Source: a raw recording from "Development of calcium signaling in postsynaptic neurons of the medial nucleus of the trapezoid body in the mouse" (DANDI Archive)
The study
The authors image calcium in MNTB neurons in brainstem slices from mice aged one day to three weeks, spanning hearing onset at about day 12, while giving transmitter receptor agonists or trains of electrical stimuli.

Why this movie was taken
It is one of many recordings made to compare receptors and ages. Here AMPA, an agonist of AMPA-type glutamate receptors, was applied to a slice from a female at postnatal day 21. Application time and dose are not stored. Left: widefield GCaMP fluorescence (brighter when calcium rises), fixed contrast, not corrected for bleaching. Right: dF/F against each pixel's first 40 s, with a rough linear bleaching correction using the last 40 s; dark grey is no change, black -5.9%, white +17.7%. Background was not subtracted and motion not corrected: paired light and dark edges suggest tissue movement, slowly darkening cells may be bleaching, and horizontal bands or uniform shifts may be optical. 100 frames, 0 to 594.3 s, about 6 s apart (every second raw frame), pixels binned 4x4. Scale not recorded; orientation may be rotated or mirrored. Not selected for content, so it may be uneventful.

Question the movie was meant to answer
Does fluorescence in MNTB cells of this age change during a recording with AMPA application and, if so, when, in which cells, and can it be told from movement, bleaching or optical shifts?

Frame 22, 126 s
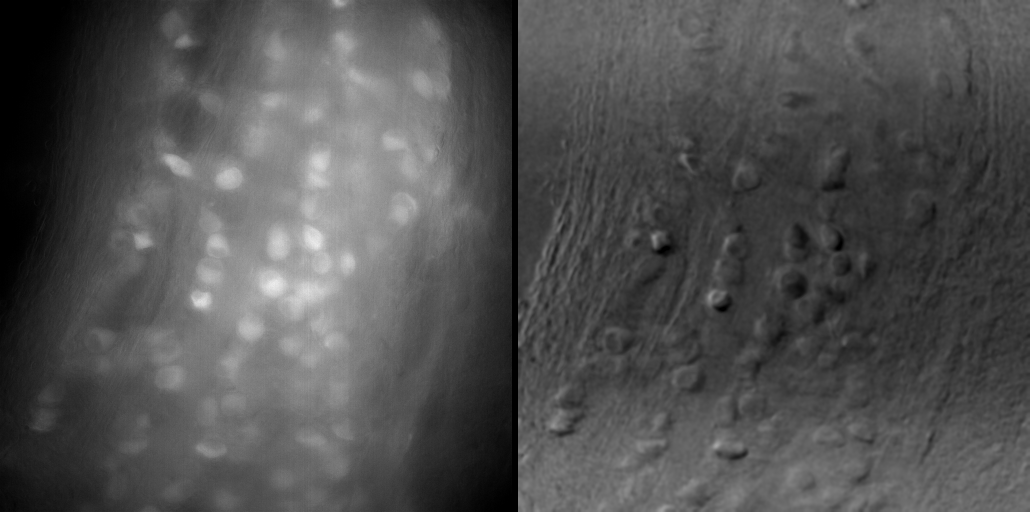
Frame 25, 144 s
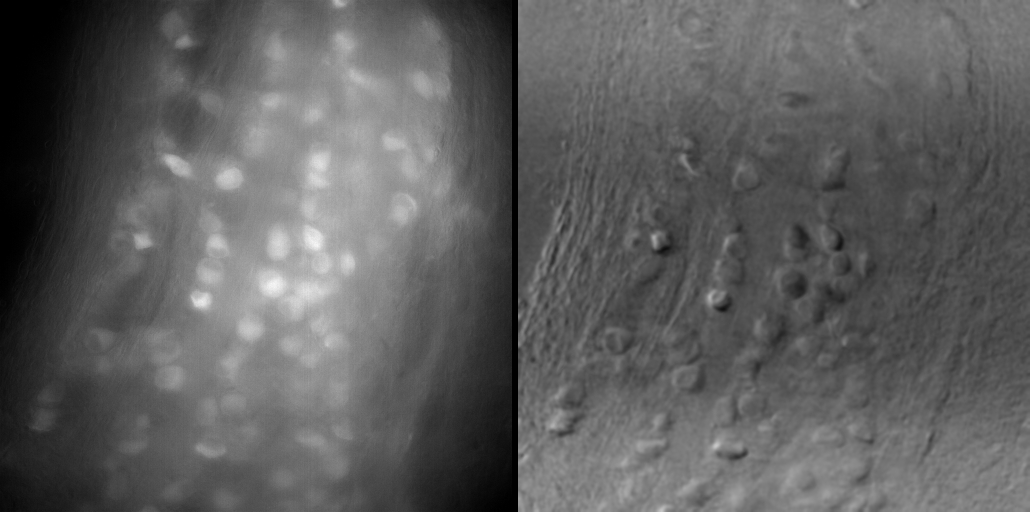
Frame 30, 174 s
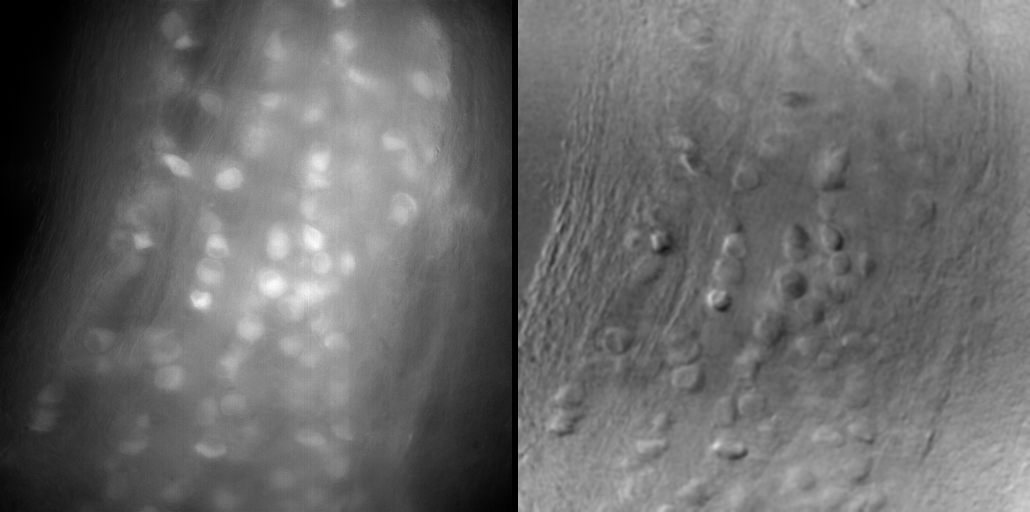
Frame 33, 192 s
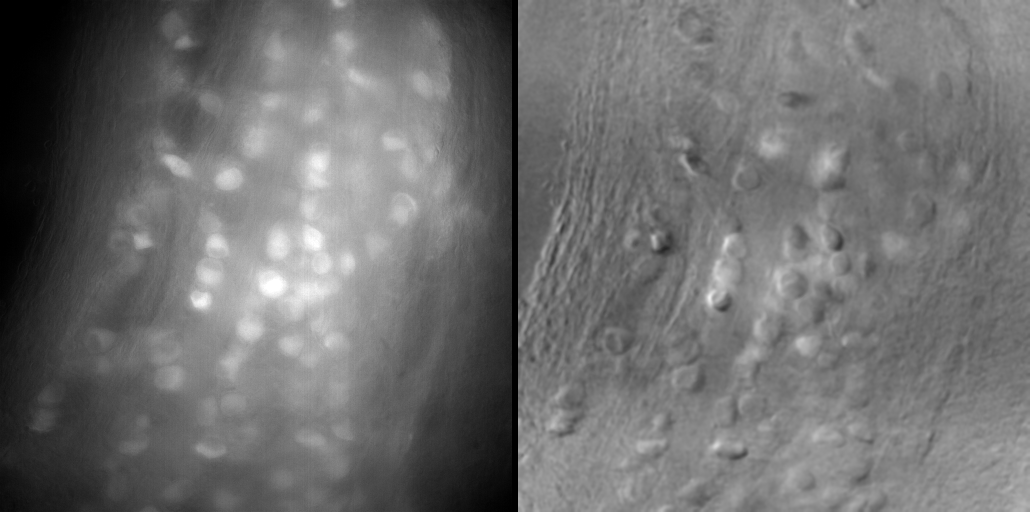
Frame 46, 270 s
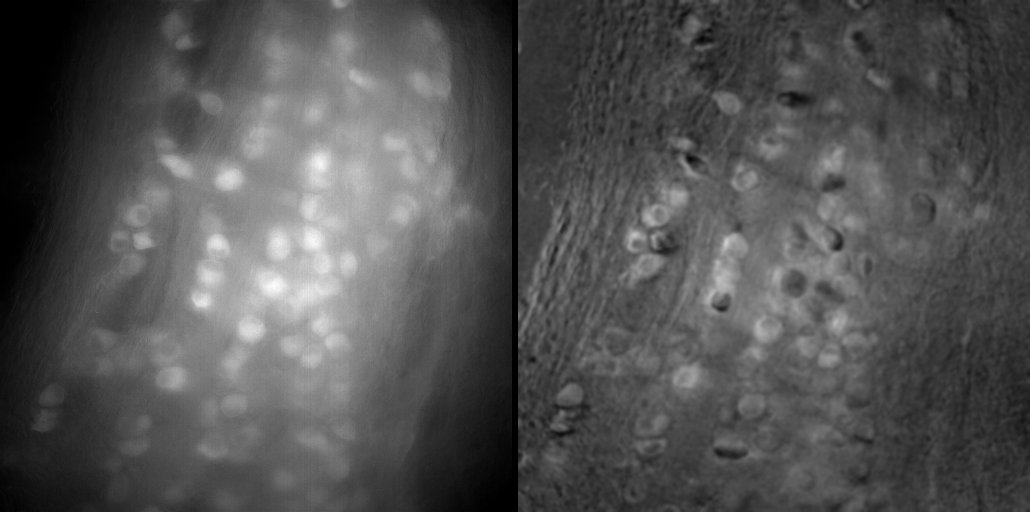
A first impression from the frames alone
Two-stage onset: a small near-synchronous step, partial relapse, then a larger staggered calcium climb. Seen: about 18 scattered somata step up slightly at 168 s, some slip back by 180 s, and from 186 s a partly overlapping set climbs much further, peaking around 204 to 216 s. Rims and fibre relief stay nearly steady. Inference: one smooth drug wash-in predicts staggered onsets, not a shared step followed by a pause. The step could be a circuit event, such as AMPA exciting axons or local inputs so that many cells receive transmitter at once, with direct receptor-driven entry following. Mixing at the solution switch or a brief light change could also produce the step.

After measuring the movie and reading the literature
AMPA hits many neurons together, then slowly builds
In one brain slice from a three-week-old mouse, 20 of 108 measured spots on auditory brainstem cells brightened together by about 1%, paused for about 20 seconds, and then 11 of those 20, plus 4 others, rose higher at staggered times; the joint start occurs in all five AMPA-labelled recordings opened and so probably marks drug arrival, whereas the pause and second rise are common only in this one.

Tests that would settle the cause could not be run: no application time, dye, blocker or vehicle movie is available. What follows separates the seen signal from inferred cause.

AMPA was washed onto MNTB neurons whose glycinergic cells carry GCaMP6f. Did their calcium rise in two stages, and does the first need a circuit explanation?

The first stage is real. In registered data with surrounding light removed, 20 of 108 measured somata brightened between 162 and 168 s and none dimmed. The only larger-than-usual earlier count, 6 at frame 22, accompanies a field-wide brightening. The change fills whole, separate somata and coincides with about 0.1 px of movement or less. Cell counts vary with region size (11 to 19 of 88).

The second stage is also real. After about 18-24 s, 15 cells climbed by more than 1%, starting between 186 and 204 s; 11 of them had stepped, far above chance. Stronger steps went with earlier and larger climbs. The relapse is weaker than described: 7 of 20 fell, 6 rose and 7 held. Nine step cells did not climb early. Recruitment continues for minutes, reaching 69 of 88 regions, though movement weakens timing after frame 37.

The other movies change the interpretation. All four other AMPA-labelled recordings, one of uncertain drug, also start together, at 144-174 s; DHPG in the same mouse does not. A shared start thus looks like the ordinary mark of AMPA arriving, and the premise that smooth wash-in predicts staggered starts fails in this set. Pause then climb affects 16/23 step cells here but 1/39, 0/13, 2/22 and 0/51 elsewhere. The uncertain P5/7 movie does show some late risers without a step.

Could processing produce it? No projection was used; averaging over about 113 pixels reduces rounding, and the dF/F panel was not used for traces. But only every second raw frame is kept, so 'synchronous' means within about 6 s, and out-of-focus light in widefield images makes sizes approximate.

The best account is direct AMPA onset followed by a slice-specific second stage. Uneven drug rise is the simplest cause, since the chamber turns over in about 10-15 s. Slow depolarisation or failing calcium control, known in overstimulated cultured neurons, is the main alternative. Desensitisation is reported absent at P16-18. Synaptic drive is not excluded.

The source paper reports the AMPA response and plots traces in Fig. 2A and 2C, unavailable here; the text read does not describe two stages. PMC12839610 is nearest in pattern, but there early and late cells are different types. With one slice, interest is modest.

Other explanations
1. CIRCUIT EVENT (the reader's idea: AMPA excites axons or local inputs). For: synchronous within one 6 s interval, no spatial order; the source cites a study entitled 'Presynaptic diversity revealed by Ca2+-permeable AMPA receptors at the calyx of Held', not readable here. Against: shared onset occurs in 5 of 5 AMPA-labelled movies and in 4 runs into the main response without a common pause, so synchrony needs no circuit. About 15%, not excluded.

2. OPTICAL GAIN OR LIGHT CHANGE. Against: survives subtraction and ratio, 20 rises against 0 falls, r=0.21 with contrast. Slow field brightening at 126-144 s does look partly optical but precedes the step. Under 3% for the step.

3. MOVEMENT OR FOCUS. Against: about 0.1 px or less at the step, filled-soma differences. Under 3% for step and early climb; relevant after frame 37.

4. MIXING AT THE SOLUTION SWITCH. For: pause in one slice only; chamber turnover is about 10-15 s (0.5 mL at 2-3 mL/min). Untestable without a dye. About 45% as the cause of the two stages.

5. DELAYED CALCIUM DEREGULATION. For: staggered, later than a first rise, spreads over minutes. Against: step-and-climb cells fell back from 3.9 to 2.4% by frame 46; viability not measured.

6. GABA/GLYCINE DELAY, as in hippocampus. Against: here 11 of 15 climbers also stepped, rather than early and late cells being separate types. The source reports GABA/glycine calcium responses gone by P7, which does not exclude inhibition.

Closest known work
PMC13679670 (opened): nearest by preparation; same dataset, AMPA-evoked calcium rise, smaller at P21. Passages read do not describe onset timing or two stages.

PMC12839610 (opened, passages): nearest by pattern; hippocampal neurons answer domoic acid or glutamate with early and delayed rises. Same: staggered cells under an agonist. Differs: early and late are different cell types, delayed by GABA; here 11 of 15 climbers had stepped.

PMC9313431 (opened, passages): delayed calcium deregulation in cultured cortical neurons after 100 uM glutamate, random timing after a first rise. Same: two phases, staggered second. Differs: initial NMDA-receptor-mediated rise, cultured, ends in collapse.

PMC2968719 (opened, passages): review of calcium entry in ischaemia, with AMPA receptors and a secondary rise. Background only.

PMC6468103 (Lujan 2019, not available): a lead only.

Left as new: the step-pause-climb sequence in MNTB cells under AMPA, in one slice.

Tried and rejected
A gain or light artefact was tested by ratio, subtraction and contrast correlation, and rejected. Movement was tested by patch registration and rejected for frames 28-36. Double counting and 8-bit rounding were tested and rejected. An apparent synchronous event at frame 47 rides on a light dip at frame 46: 36 rises by subtraction but only 5 under the joint test. Frames 67-68 have many rises and falls with 0.5-0.8 px motion and were treated as motion. A centre-to-edge wave: climb size against distance is weak (rho -0.18 to -0.23), step size unrelated; later onset with distance (rho 0.40) includes motion-affected frames. The first two-stage count used onset frames chosen by eye (11/16); one automatic rule replaced it (16/23). The DHPG movie under that rule gives 1/4, on drift rather than an onset. The first registration script failed and was rewritten.

